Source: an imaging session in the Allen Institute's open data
# A visual cortex neuron prefers an axis that its sampled synapses do not favour

The simplest account of a tuned neuron is that it fires most for the stimulus that excites it most. This session compares the two sides of that account in one cell of mouse primary visual cortex, by watching glutamate arrive at 138 places on the dendrites while the cell body reports its own activity. The two sides disagree. The cell responded best to two directions of motion that brought no extra glutamate to the sampled dendrites as a whole, and clearly less to one branch.

The synapses held two further surprises. Their responses slid earlier and later together from trial to trial, in a pattern that points to the mouse moving its eyes. And the largest sustained signal on the dendrites came from an input that was active in front of a blank screen and shut down whenever a grating appeared.

## The cell and the experiment

The cell body lay 154 µm deep, in layer 2/3, and the cell is presumably a pyramidal neuron. Such cells collect thousands of excitatory synapses, from layer 4, from their neighbours, from the thalamus and from other cortical areas. Earlier work showed that single synapses on them are tuned for orientation, and that one branch can carry many different preferences (summarised by Petousakis et al., 2023, eLife).

The neuron carried two sensors. The green one, iGluSnFR4f, reports glutamate release at individual synapses (Aggarwal et al., 2025, Nature Methods). It shows what the axons deliver, but not how much voltage each synapse produces. The red one, RCaMP3, reports calcium. Sharp calcium rises in the cell body, called events here, stand in for firing, though they probably miss many single spikes and include some noise.

A fast two-photon microscope followed two planes at once. One held the cell body and three basal dendrites, with 71 release sites. The other, 45 µm higher, held one long branch and two short pieces, with 67 sites. A site is one synapse, or a few within a micrometre or two of each other, and only active ones could be seen. Calcium rose with the cell body's events in the basal dendrites and the long upper branch, as expected if they belong to this cell. The two short pieces gave no such confirmation.

The mouse, a 14-week-old male, was head-fixed on a running disc and had no task. For about 19 minutes it saw gratings drifting in eight directions, plus a blank, each 40 times. A grating lasted two seconds and its bars passed twice a second. Neither running nor the eyes were recorded, but the brain alternated between jostling and lying still, which separates "moving" trials (48%) from "still" ones. Signal sizes below are changes in fluorescence, in percent of baseline.

## The cell's preference is missing from its summed input

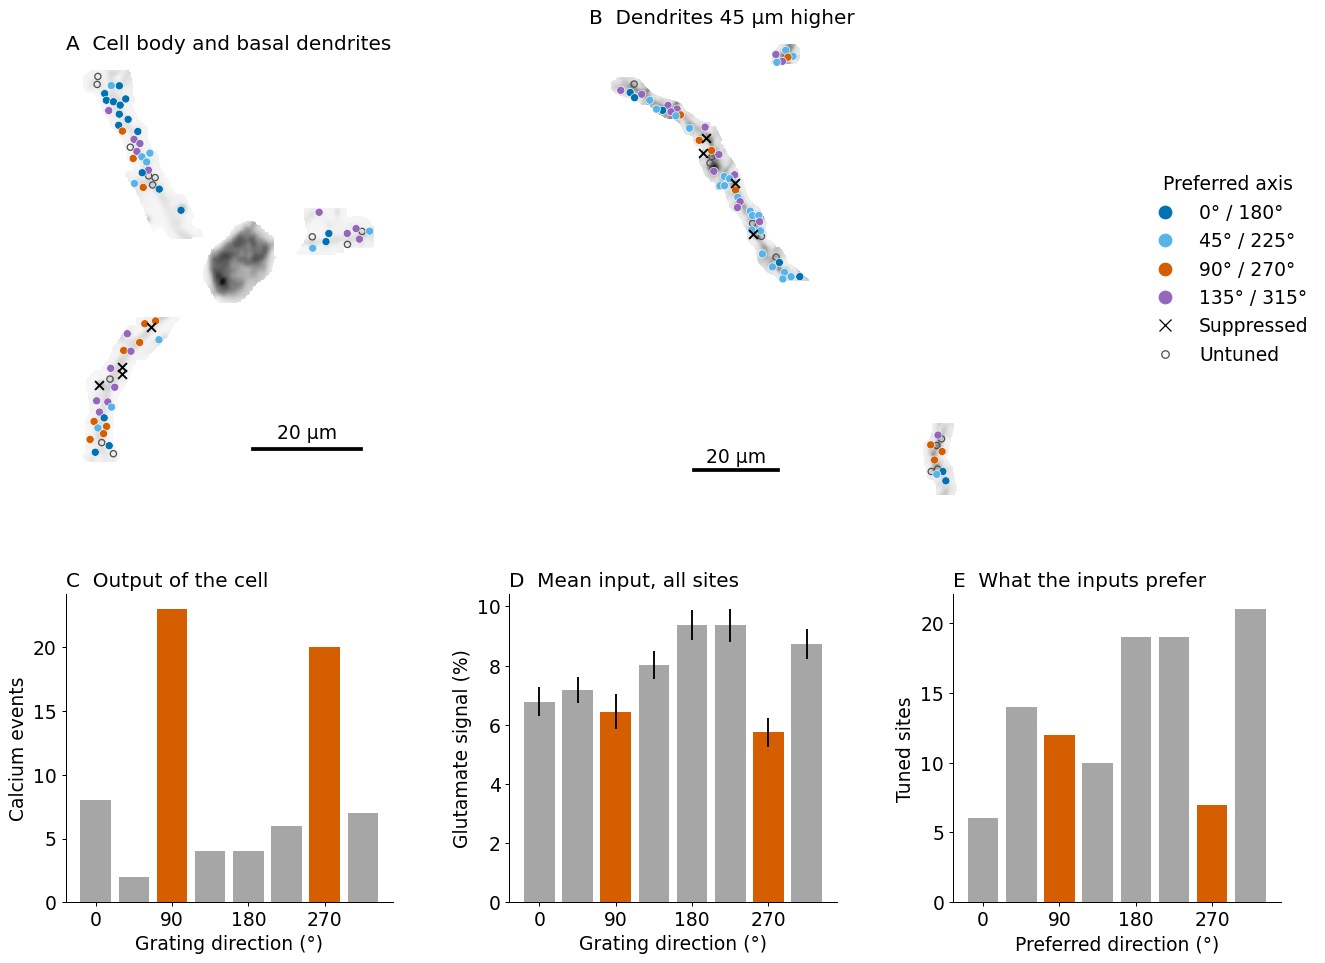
The cell responded sparsely and favoured one axis of motion, 90° and its opposite, 270° (panel C). These two directions drew 43 of its 74 events during gratings, or 58%, where chance would give 25% (p < 0.001). Even so, only 36% of those trials held an event, against 12% for other directions and none for the blank. Sharp calcium rises in the upper dendrites showed the same preference.

The preference was clearest in the largest events. Counting smaller rises as well lowered the share to 43%. The cell body's mean calcium, which includes some background, was milder still in its tuning: it rose by 7% for this axis and by 5% for the other directions, with 315° close behind 270°.

The inputs were reliably tuned, but to everything (panels A, B and E). Of the 138 sites, 115 distinguished between directions, and none did when the directions were shuffled. A typical tuned site rose by 20% for its best direction and by about a third as much for the perpendicular ones. Leaving aside those that gratings suppressed, 108 tuned sites remain. Only 19 of them preferred the cell's axis, while 25, 33 and 31 preferred the other three axes, a spread consistent with an even share.

Averaged over all sites, glutamate rose by 6.1% for the cell's two directions and by 8.2% for the other six (panel D). The ratio is 0.74, and it stayed below one in moving trials, in still trials and without the two unconfirmed pieces of dendrite. But the shortfall came mainly from the long upper branch, where the ratio was 0.54. All the other sites together gave 0.90, with a 95% range of 0.65 to 1.25, and the basal dendrites alone gave 0.87. The sample thus shows no excess of input for the cell's axis, and a clear deficit on only one branch.

So an equal vote among these synapses would not produce this cell's preference. The deciding synapses may lie elsewhere, since the sample is a small part of the tree. One basal branch did lean towards the cell's axis, though not reliably. Alternatively, the matching synapses may be electrically stronger, or inhibition may cancel the other directions. Cells of this kind keep their orientation preference after losing the apical tuft, and shift it only slightly after losing two basal dendrites (Park et al., 2019, Nature Communications). That fits the idea that a few branches need not resemble the whole.

## The cell keeps time with some of its inputs

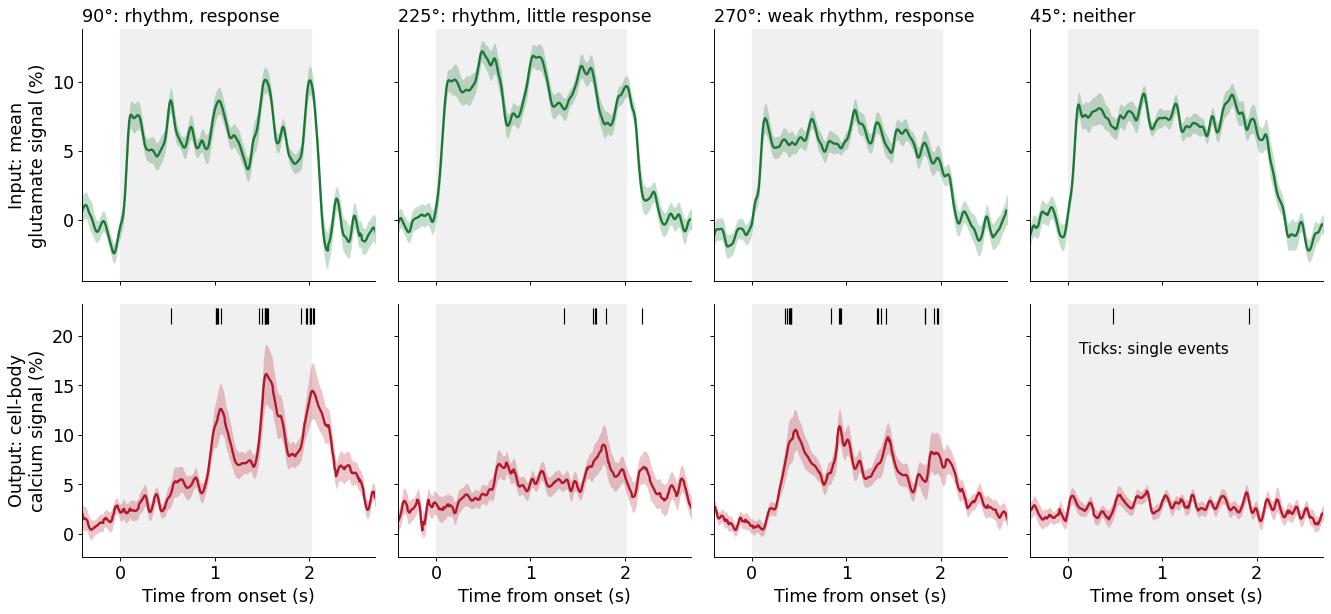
A neuron has a threshold, so inputs that arrive together can do more than the same inputs spread out. The 90° grating fits this idea. Summed glutamate rose and fell with each passing bar, and the cell's events came as it climbed to each peak, with a scatter of only 33 ms in a 500 ms cycle. The input rhythm was also present on trials without events, so it is unlikely to be an echo of the cell's own activity.

The response took time to build. The four successive bars of the 90° grating drew 1, 5, 8 and 9 events over the session, and the glutamate peaks grew modestly over the same two seconds. No such build-up occurred at 270°.

Events also came with extra input. In the 125 ms leading into a calcium rise, mean glutamate was 2.2 ± 0.8 percentage points higher than at the same moment of the same grating on trials without an event (p = 0.002). About half of that excess lasted throughout the grating, so the cell tended to respond on trials with stronger input overall. The rest was a brief peak that overlapped the calcium rise too closely to show which came first.

Timing nevertheless fails as an explanation of the preference. The 225° grating produced more glutamate than the 90° grating and a rhythm at least as deep, 3.4% against 3.0% on single trials, where a blank screen gave 1.3%. It drew 6 events against 23. The 270° grating produced only a weak summed rhythm, because the basal and upper inputs peaked about 210 ms apart and partly cancelled, yet it drew 20 events. These too kept time with the bars, but they came near the peak of the upper inputs, about 200 ms from the peak of the sum. Coincident excitation may help to set the moment of firing. Something unseen here decides which stimulus is allowed to succeed.

## The inputs shift in time together, probably with the eyes

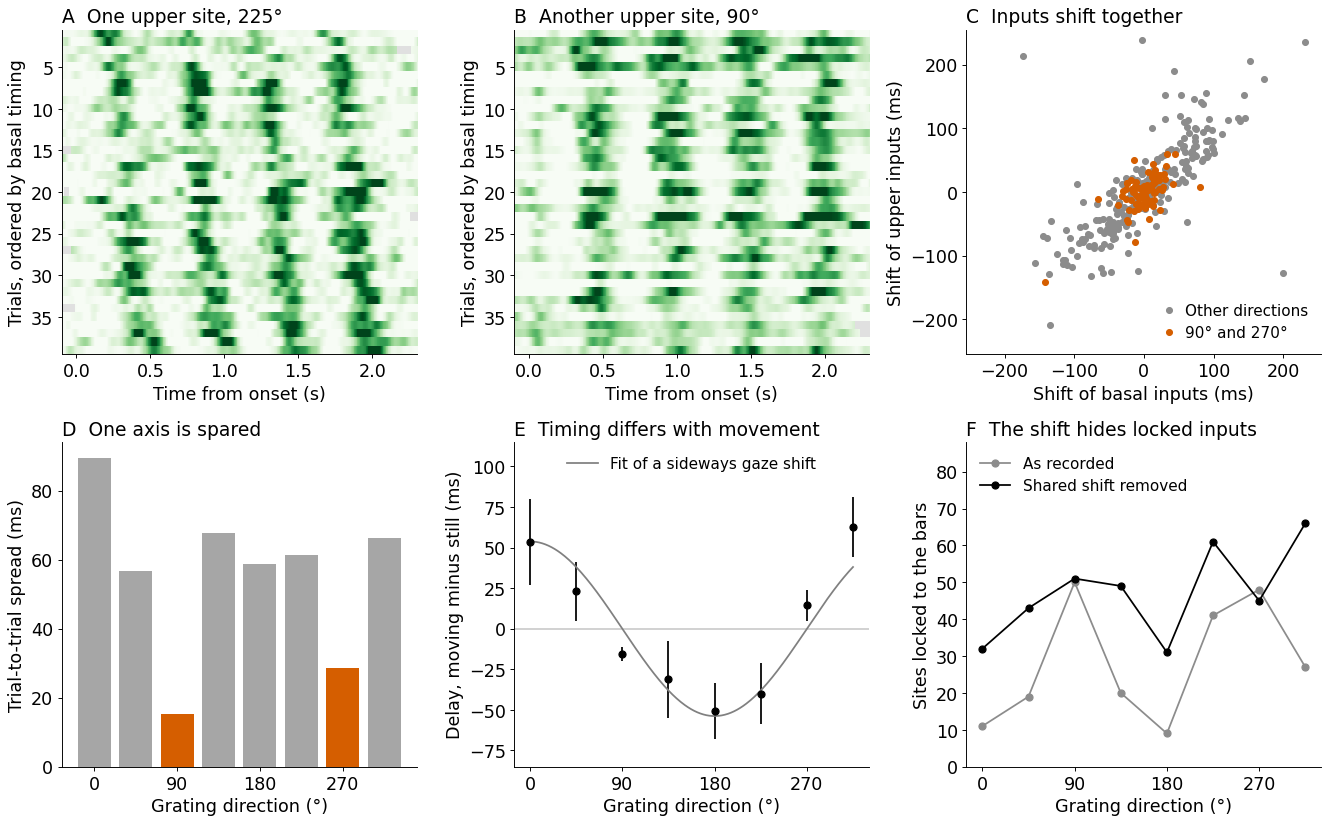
Many sites released glutamate at one fixed point in each grating cycle. This is the behaviour expected of axons whose receptive fields have separate light and dark regions, as those of simple cells and thalamic cells do. But the point was not the same on every trial. The whole set of inputs ran early on some trials and late on others.

Panel A shows one upper site, with its trials ordered by the timing of the basal sites in the other plane. Its bursts slide in step with theirs. Across trials, the shifts in the two planes correlated at 0.83 (panel C). The shifts had a standard deviation of 67 ms for six of the directions, but only 23 ms for 90° and 270° (panels B and D).

A wandering gaze would do this. When the eye turns sideways, every receptive field moves with it, and a vertical or oblique bar reaches them all sooner or later than before. A horizontal bar arrives when it always did. Head-fixed mice are known to move their eyes mainly horizontally (Meyer et al., 2020, Current Biology).

This reading makes a sharp prediction: an eye position that delays one grating must advance a grating moving the opposite way. The inputs obeyed. Shifts on consecutive trials correlated at +0.55 when the two gratings shared a sideways direction, and at −0.59 when they had opposite ones. Likewise, inputs on moving trials came 53 ms later than on still trials at 0°, but 51 ms earlier at 180°, with a cosine describing the directions between (panel E). Neither a clock error nor a general quickening with arousal would reverse sign in this way.

One grating cycle spans 25° of the visual field, so the shifts imply a gaze that varied by about 4° and sat about 3° to one side during movement. This remains an inference. It assumes that the 90° and 270° gratings had horizontal bars. It also predicts more spread at 0° and 180° than at the obliques, which was clear only for 0°.

The shifts create a convincing illusion (panel F). On average 49 sites locked to the bars for each of the cell's preferred directions, against 21 for each other direction. That looks like selective wiring of precisely timed inputs. With the shared shift removed, as judged from other sites, the counts became 48 and 47. In all, 106 of the 138 sites then locked to at least one grating. The cell's axis was the one that the shifts spared.

## Some inputs report that the grating is absent or has just ended

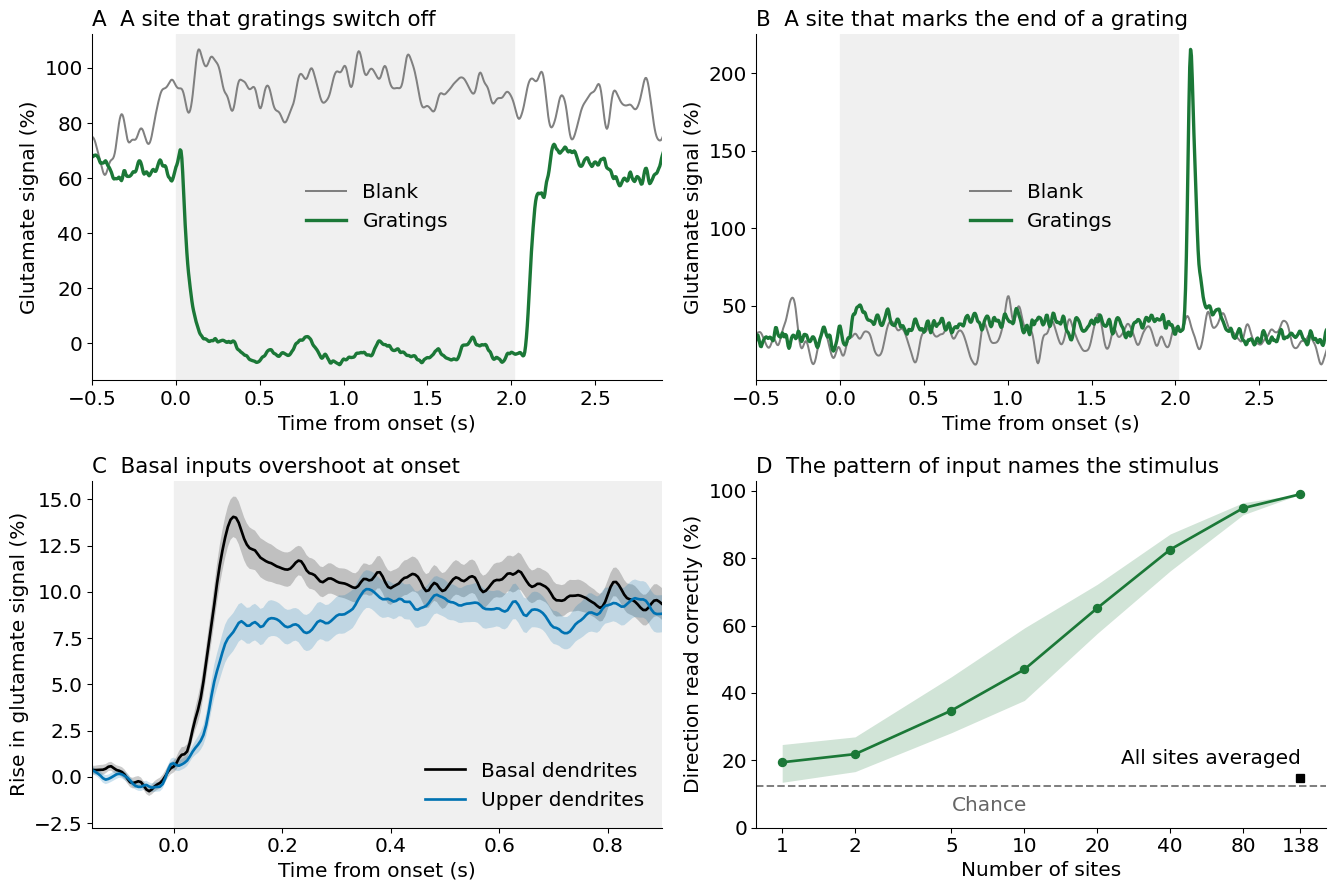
Eight sites, 6% of the total, received less glutamate during gratings than during the blank. One of them, a large site on a basal dendrite about 35 µm from the cell body, gave the biggest sustained response of any site in either plane (panel A). Its signal stood 94% above baseline during blank trials, and about two-thirds as high in the short pauses between gratings. All eight directions drove it down to or near baseline. It was halfway down 70 ms after a grating appeared, and halfway back about 100 ms after the grating ended. The drop was similar in moving and still trials, which argues against tissue motion.

Neurons that are suppressed by contrast have long been known in the visual system. In mouse visual cortex, many are inhibitory VIP cells (Millman et al., 2020, eLife). This input releases glutamate, so the message also travels by an excitatory route. Its speed would suit a thalamic axon, but that is a guess. For the dendrite, a grating means the loss of some excitation as well as the gain of more.

Eight sites, one of them among the suppressed group, gave a burst when the grating ended. Two basal sites did little else. The sharper one jumped by about 190%, peaking some 75 ms after the grating vanished, in a pulse only 45 ms wide (panel B). It did so after every direction and not at the end of a blank. The other responded after six directions but hardly at all after 90° or 270°. Release from inhibition in the presynaptic cells could produce such bursts. So could a receptive field that responds to the last bar being replaced by the blank screen.

## Branches receive somewhat different mixtures

Glutamate reached half its initial peak 65 to 70 ms after grating onset in both planes, but then took different courses (panel C above). Basal input overshot, peaking at 115 ms. Its early response was 1.26 times its sustained level, and all three basal branches overshot. Upper input began at 0.79 of its sustained level, or 0.88 on the long branch alone, and crept up over the next few hundred milliseconds. The difference held in moving and still trials, and early and late in the session.

This fits the common proposal that basal dendrites take more feedforward input and apical dendrites more feedback. The evidence is thin, however. One long branch dominates the upper sample, it is not proven to be apical, and one of the short upper pieces overshot like a basal branch.

Preferences were only loosely sorted in space. Sites less than 2 µm apart had similar tuning, with a correlation of 0.31, but at that distance they may share light or glutamate. Sites more than 3 µm apart on the same branch correlated at 0.09, against 0.03 for sites on different branches (p = 0.007). That likeness came mainly from one basal branch and the long upper branch, where 31 of 40 tuned sites preferred oblique directions. Some branches thus have a mild bias within a broad mixture, perhaps reflecting which axons happen to pass them.

## The dendrites receive far more information than their sum keeps

The pattern across all 138 sites identified the direction of a single grating on 99% of held-out trials, where chance is 12.5% (panel D above). One site gave 19% on average, ten gave 47%, twenty gave 65% and forty gave 83%. The long upper branch alone, about 60 µm of dendrite, gave 89%. The first 100 ms of input already supported 44%, and the first half second 83%. Brain motion alone gave 13%.

Averaging the sites into one signal left only 15%, or 26% if its time course was used. Most of the information lies in which synapses are active. The cell body's mean calcium gave 18%, though such a noisy measure probably understates what its spikes carry. The cell is told about every direction and appears to pass on a small part.

Adding sites helps so much partly because their fluctuations in strength were only weakly shared. Trial-to-trial variations at sites more than 5 µm apart correlated at just 0.05, a figure that imaging noise lowers. The largest shared fluctuation accounted for 8% of the variance, against 2% by chance, and it partly followed movement. Responses to preferred gratings were about 14% larger on moving trials, some of which could be optical, with little change in tuning. The cell's own event rate did not rise. These inputs behave like many separate voices with a weak common gain, even though their timing is tightly shared.

## The inputs hold steady while the cell's signal fades

Beyond the brief onset overshoot, the inputs showed little net adaptation. The response to a site's preferred grating averaged 21.8% in the first half second, which includes the delay before it began, and 21.6% in the last. Across the session it was 24%, 22% and 23% in successive thirds. A readout fitted to the first third still identified 96% of the gratings in the last.

The cell body's events, in contrast, fell from 38 to 24 to 12 across the same thirds. The cell may have become less excitable, or more inhibited, as the gratings grew familiar. But its red fluorescence also dimmed by about a quarter and the focus drifted, so fading sensitivity could explain much of the decline. The firm result is on the input side: the tuned excitation was still arriving at the end.

## What this one cell shows

In this neuron, a broad, stable and highly informative supply of excitation accompanied a sparse output. At the sampled sites, the cell's preference could not be read from the amount of glutamate, the number of matching synapses or the depth of their joint rhythm. Whether that is typical cannot be judged from one cell and a few branches. It points to what was not measured: the strength of each synapse, the rest of the tree, and inhibition.

